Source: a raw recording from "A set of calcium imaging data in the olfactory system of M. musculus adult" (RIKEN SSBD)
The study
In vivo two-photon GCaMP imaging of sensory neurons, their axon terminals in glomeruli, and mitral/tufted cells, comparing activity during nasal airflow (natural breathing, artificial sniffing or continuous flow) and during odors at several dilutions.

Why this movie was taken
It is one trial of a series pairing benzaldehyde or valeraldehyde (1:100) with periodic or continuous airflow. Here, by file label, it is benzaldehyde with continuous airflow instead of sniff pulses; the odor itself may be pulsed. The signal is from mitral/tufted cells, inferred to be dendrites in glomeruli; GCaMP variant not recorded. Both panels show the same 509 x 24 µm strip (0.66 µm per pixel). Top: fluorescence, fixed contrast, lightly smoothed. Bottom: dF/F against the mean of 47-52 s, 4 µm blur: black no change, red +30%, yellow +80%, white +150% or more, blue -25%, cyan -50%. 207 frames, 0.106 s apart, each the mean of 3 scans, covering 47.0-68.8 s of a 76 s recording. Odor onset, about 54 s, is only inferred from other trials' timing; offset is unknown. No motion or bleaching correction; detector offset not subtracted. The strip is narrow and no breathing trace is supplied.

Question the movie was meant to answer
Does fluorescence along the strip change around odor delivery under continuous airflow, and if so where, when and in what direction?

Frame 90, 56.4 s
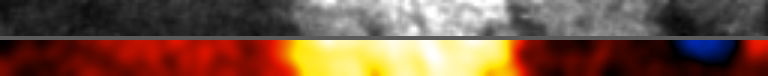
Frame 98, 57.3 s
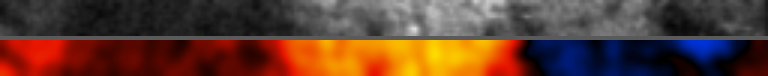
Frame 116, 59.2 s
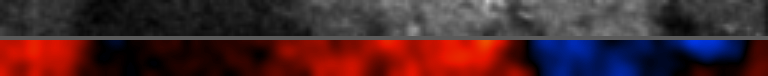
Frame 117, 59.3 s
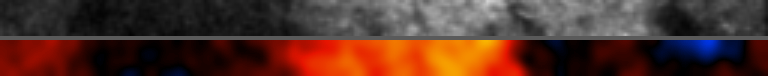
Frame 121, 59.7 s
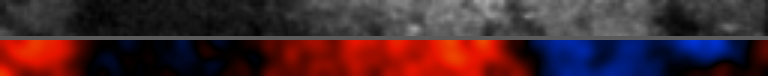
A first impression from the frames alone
The fading response looks like two layers: a collapsing tonic pedestal and a pulse-locked part that hardly adapts. Seen: from 56.1 to 60.65 s the lows fall from about 75% to 15% above baseline. High-to-low swings change much less, from about 50-55% early to about 40% mid-train and 40-48% at the end. Most of the fading is therefore loss of the level between pulses. Inference: simple sensory adaptation that scaled the whole response should shrink swings and lows together. A tonic source (slow odor clearance, slow glutamate or persistent local excitation) may decline separately from a phasic input that is refreshed each pulse. Established knowledge: GCaMP decay makes closely spaced responses summate and the indicator is nonlinear near its top range, so both could distort this split. Early values also approach the display limit, although the raw file need not saturate there.

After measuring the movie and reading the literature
Odor response fades mostly between pulses
In 2 of 2 recordings with benzaldehyde in steady airflow, one patch of a mouse's olfactory bulb lost most of its signal between odor pulses over about 5 seconds while the extra rise at each pulse stayed nearly the same size, although a sensor near its brightness limit could have produced part or all of this difference.

An odor response that fades can do so in two ways: every part shrinks together, or one part runs down while another persists. The first reader proposed the second. The test that would settle it, the indicator's ceiling, is not available. Fitted jointly, a single shrinking response behind a ceiling near 165% explains five trials almost as well as steady pulses on a falling level (553 v 540). The two-layer reading is therefore favored for benzaldehyde only, and not established.

The observation itself is firm. Between 56.1 and 60.3 s the level between pulses fell from 75% to 15% above baseline while the rise at each pulse stayed at 38-44%. In 2 of 2 benzaldehyde trials in continuous airflow, late lows were 0.31 and 0.18 of early ones, and rises 1.04 and 1.05. Less favorable measures of the swing give 0.77-0.87 (falls) and, in the replicate, 0.84 (first harmonic). All trials come from one patch. Averaging three scans cannot produce the difference: a simulated proportional response keeps a swing ratio of 0.51. Drift, clipping and neighboring light do not explain it.

The same patch under another odor is a useful control. With valeraldehyde, also pulsed at 0.6 s, fluorescence falls nearly twice as fast from moderate brightness, though few samples exist near the top and there the odors do not differ clearly. Deconvolution leaves a declining benzaldehyde pedestal. Indicator decay alone is thus an unlikely source of the high early lows; benzaldehyde probably keeps driving the patch between pulses. That is inference. Lingering odor with receptor adaptation, decaying glomerular excitation and growing subtractive inhibition would look alike.

The pattern is not general. Valeraldehyde in continuous air shows it weakly (2 of 2), and its fits do not favor the additive form. Periodic airflow shows it in 0 of 2: with valeraldehyde the lows stay flat, and with benzaldehyde level and swing collapse together, to a tenth for the swing. The airflow contrast is a lead resting on one periodic trial per odor.

The nearest paper opened, PMC8059884, already reports adapting, tonic and inhalation-coupled glutamate drive varying with odorant in one glomerulus, with clearance as a possible cause. What is left is the unequal change of between-pulse level and pulse swing within one train, which I did not find in the passages read; the source paper was unavailable. Deciding tests: measured indicator kinetics and ceiling, lower concentrations that keep the signal far from it, unaveraged traces, glutamate imaging in the same glomerulus, and a recorded odor waveform.

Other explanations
1. One common adaptation gain behind a compressive indicator: about 35%, raised after the joint test. For: one shared ceiling of 155-180% fits all five trials at 553-560, against 540 for additive without a ceiling, and fits the three valeraldehyde trials better (about 314-321 v 348); with a 155% ceiling, lows and falls shrink alike in 153 (x0.11, x0.12) and nearly so in 152 (x0.20, x0.22). Against: in the two benzaldehyde trials additive still fits better (192 v 235); rises shrink less than lows (x0.36 v x0.20; x0.30 v x0.11); the ceiling would lie just above the observed 152%. Blocks reaching 215-230% are weak evidence, because dim blocks were rescaled by the patch average. Residuals are autocorrelated, so fit differences overstate certainty. This rival too needs benzaldehyde to drive the patch longer per pulse than valeraldehyde.
2. Indicator decay and summation alone: about 5%, for the fall-rate and deconvolution reasons above.
3. Two mixed populations inside the patch (cell types), one tonic and one phasic: about 5%; two side-by-side domains are not seen.
4. Stray light from the left strip: about 3%. In 153 that strip is at baseline by 56.1 s while the patch low is 73%.
5. Averaging, drift, bleaching or display: about 2%. Averaging three scans was simulated: a truly proportional response keeps a swing ratio of 0.51 (5-95%: 0.45-0.59), against 1.07 and 0.84 measured the same way. The missing offset subtraction scales the patch uniformly (inference).

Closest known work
Nearest: PMC8059884 (opened by passages), glutamate imaging on mitral/tufted dendrites. Same: adapting and facilitating responses over successive inhalations; tonic components; in awake mice the same glomerulus tonic for one odorant and breathing-coupled for another; odor sorption or clearance offered as a reason for odor differences. Left as new: the between-pulse level and pulse swing changing by different factors within one train in continuous airflow, not found in the passages read.
PMC8578712 (opened by passages): blocking multisynaptic excitation reduces adaptation across inhalations and can leave tonic signals.
PMC6597857 (opened by passages): prolonged excitation after single inhalations, proposed to shape tonic excitability.
PMC4585128 (opened by passages): habituation after 30 s odor, attributed to peripheral adaptation.
PMC8474650 (opened by passages): output adapts more than receptor input over repeated 3 s presentations.
PMC3610170 (opened by passages): sniff-wise model with a habituation parameter.
PMC9145232 (not opened, abstract): mitral/tufted cells follow odor pulse frequencies up to at least 20 Hz.

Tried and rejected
- Common gain without a ceiling: rejected in both benzaldehyde continuous trials.
- Common gain with a shared ceiling: not rejected; nearly equal overall, worse for benzaldehyde, better for valeraldehyde.
- Linear deconvolution at 0.15-0.5 s: larger values drive even valeraldehyde lows strongly negative; the decline in benzaldehyde lows remains throughout. At 0.25 s the swing goes from 107 to 97 with 77 in the last cycle (152) and from 114 to 86 (153), so it is not perfectly constant.
- A model letting pulse amplitude decay gave no gain for benzaldehyde, but its parameterization was awkward and it is not relied on.
- Averaging, neighbor light, drift, repeated frames and clipping: rejected as causes.
- One simple slow component for the train and afterwards: unlikely, since the signal dips near 61 s and then rises to a lasting 20-28%.
- Not possible here: measured indicator kinetics and ceiling, odor waveform, unaveraged scans, glutamate imaging.

